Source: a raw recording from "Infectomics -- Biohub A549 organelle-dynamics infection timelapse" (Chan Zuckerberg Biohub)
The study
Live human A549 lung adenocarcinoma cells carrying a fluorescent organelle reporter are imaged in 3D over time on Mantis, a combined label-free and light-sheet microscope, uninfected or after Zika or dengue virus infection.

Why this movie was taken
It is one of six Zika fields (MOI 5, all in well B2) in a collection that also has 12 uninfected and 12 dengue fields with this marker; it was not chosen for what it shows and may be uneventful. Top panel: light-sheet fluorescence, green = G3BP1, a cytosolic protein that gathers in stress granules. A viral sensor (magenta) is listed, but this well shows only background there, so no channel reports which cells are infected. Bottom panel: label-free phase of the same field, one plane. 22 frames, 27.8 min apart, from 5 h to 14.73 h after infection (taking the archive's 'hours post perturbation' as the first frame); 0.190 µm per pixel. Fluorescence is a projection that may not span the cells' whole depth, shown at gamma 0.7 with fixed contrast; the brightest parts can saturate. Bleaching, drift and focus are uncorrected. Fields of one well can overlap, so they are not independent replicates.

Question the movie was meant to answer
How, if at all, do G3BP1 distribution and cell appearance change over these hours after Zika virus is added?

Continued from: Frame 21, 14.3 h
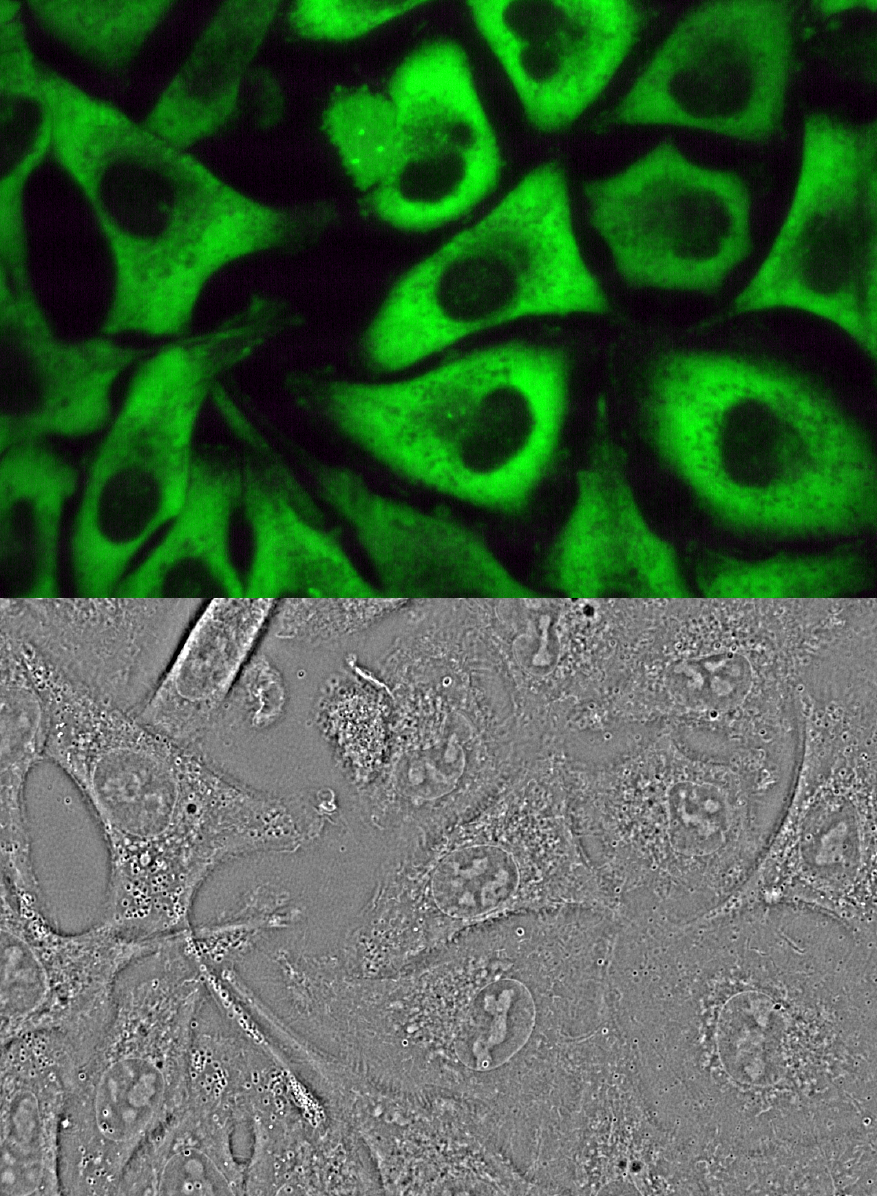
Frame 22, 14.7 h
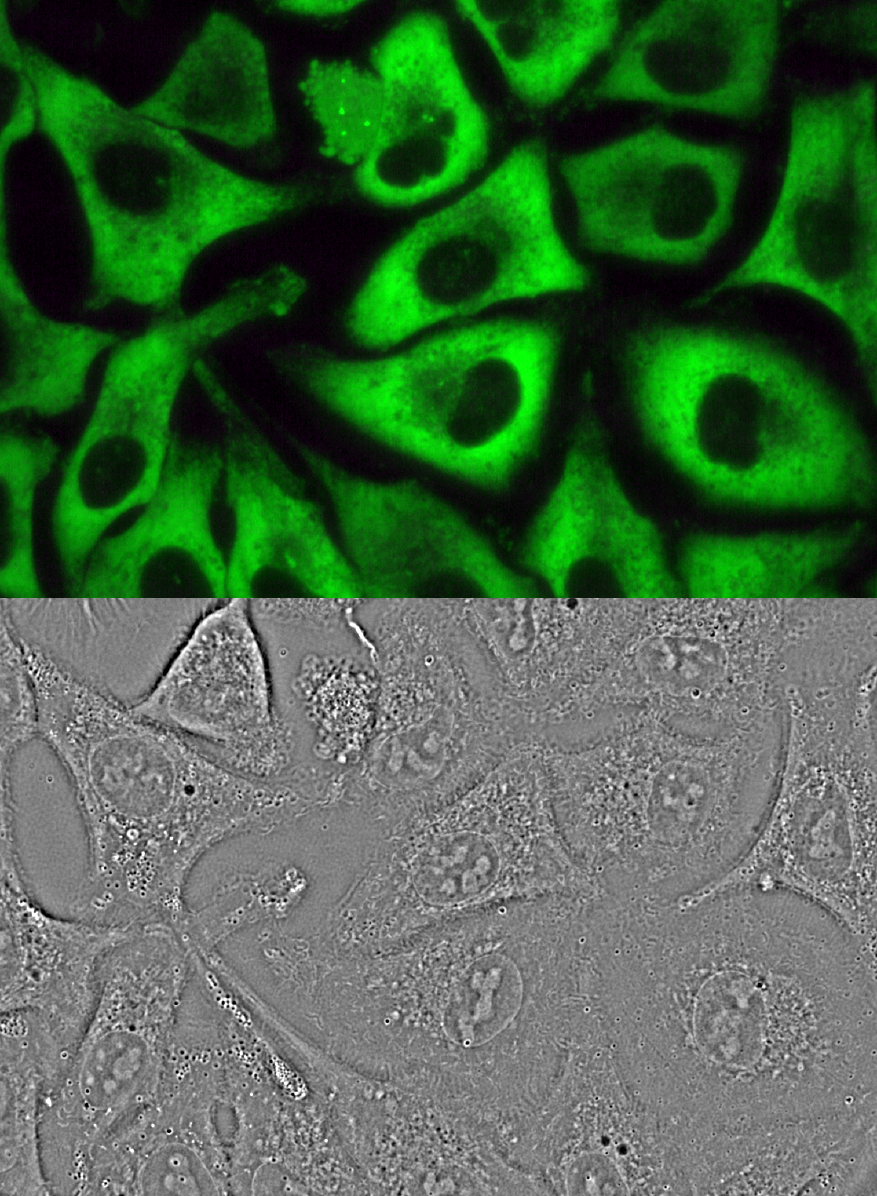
The cells are still reshaping at the end, with no general stress-granule response by 14.7 h. The returning cell widens from a column into a triangle with a granular margin toward the spindle cell, so it has probably re-established a broad leading edge. The left spindle cell's side branch extends further as a thin lamella, almost reaching the broad cell beside the compact one. The third-division daughter below turns its streaky lamella into a thicker, G3BP1-filled process with a ruffled tip, so cytosol follows the protrusion.

The whole field jumps about 5 µm together in this last frame, so only changes between neighbouring cells count as movement. Nuclei still exclude G3BP1 as before. The compact cell turns spiky again but keeps only about four specks. The broad cell's nucleus is again notched, with the small G3BP1-free spot still above it and two bright specks between them, too few for a stress-granule response.

Across the movie, cells crawled, three divided, and G3BP1 stayed largely dispersed. That argues against widespread, sustained granule assembly, but brief granules between frames could be missed and infection itself remains unresolved.

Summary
G3BP1 is normally dispersed in the cytosol. When stress stalls translation, untranslated mRNA can drive it into stress granules. Viral double-stranded RNA can trigger this through PKR, but in other work Zika limits granule assembly and uses G3BP1 to promote its own replication (PMC6613768).

From 5.0 to 14.7 h nearly all these cells kept G3BP1 diffuse and outside intact nuclei. Meanwhile they migrated and divided. Spindle cells ruffled, reversed and switched leading ends, probably as competing sites of actin assembly gained or lost dominance. One cell left the field around 11 h and had returned by 14.3 h.

Three cells divided. Pairs of daughters had appeared by 8.7, 10.1 and 11.0 h. In the first two divisions G3BP1 spread into the former nuclear space, as expected after envelope breakdown, and the new nuclei excluded it again. No granules appeared during any of them. Daughters and new protrusions filled much of the open space.

Only one compact cell carried prominent, lasting bright patches, visible from 5.5 h and later sharpening into about three or four round specks. It spread from about 170 to 270 µm² by 9.6 h and survived with a changing margin.

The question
This movie answers partly. G3BP1 distribution barely changes: 5.0, 7.3, 10.1, 12.9 and 14.7 h all show diffuse cytosolic signal with fine mottling, and no general granule response. The compact cell's few specks (5.9, 10.1, 12.9, 14.7 h) are the main exception; their persistence through changes in the margin favours granules or aggregates over folds. A few juxtanuclear specks elsewhere stay sparse.

Cell appearance does change, through migration, division and crowding. Two uninfected fields from the neighbouring well also show diffuse G3BP1, crawling spindle cells and granule-free divisions. No widespread cell death or rounding other than for mitosis is seen.

The movie cannot attribute anything to Zika: infection is unmarked, control cells behave similarly, and recording ends at 14.7 h. Low infection, early infection and suppressed granules all fit, and granules lasting under 28 min could be missed.

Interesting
1. The compact cell shows no visible nucleus yet spreads and remodels its margin over almost ten hours. It may be an anucleate fragment, or a stressed cell whose nucleus is hidden. I am confident it remains active, but unsure what it is. A DNA dye and full z-stack would settle this; TIA1 and poly(A) RNA staining, with cycloheximide to dissolve true stress granules, would test the specks.

2. A few broad cells have notched nuclei, sometimes beside a G3BP1-poor patch (7.3, 14.7 h). Zika replication vesicles cluster on one side of the nucleus in A549 cells in other work (PMC13288479), but clustered organelles or recent mitosis could do so too: one of the clearest examples here is a new daughter, uninfected daughters also have lobed nuclei, and the lower-right cell's nucleus was already slightly flattened at 5.0 h. Confidence in a viral cause is low. Staining for NS3 or dsRNA, Golgi and lamin, compared with mock fields, would test it.

3. A narrow process at the lower left stays packed with refractile vesicles (10.1–14.7 h); similar vesicles already crowded that spindle cell's ends by 5.9 h. The cell may be holding lysosomes or lipid droplets in a trailing process. The accumulation is clear, but its identity is a guess, and uninfected cells hold similar clusters. LysoTracker and BODIPY imaging, with microtubule disruption, would test it.

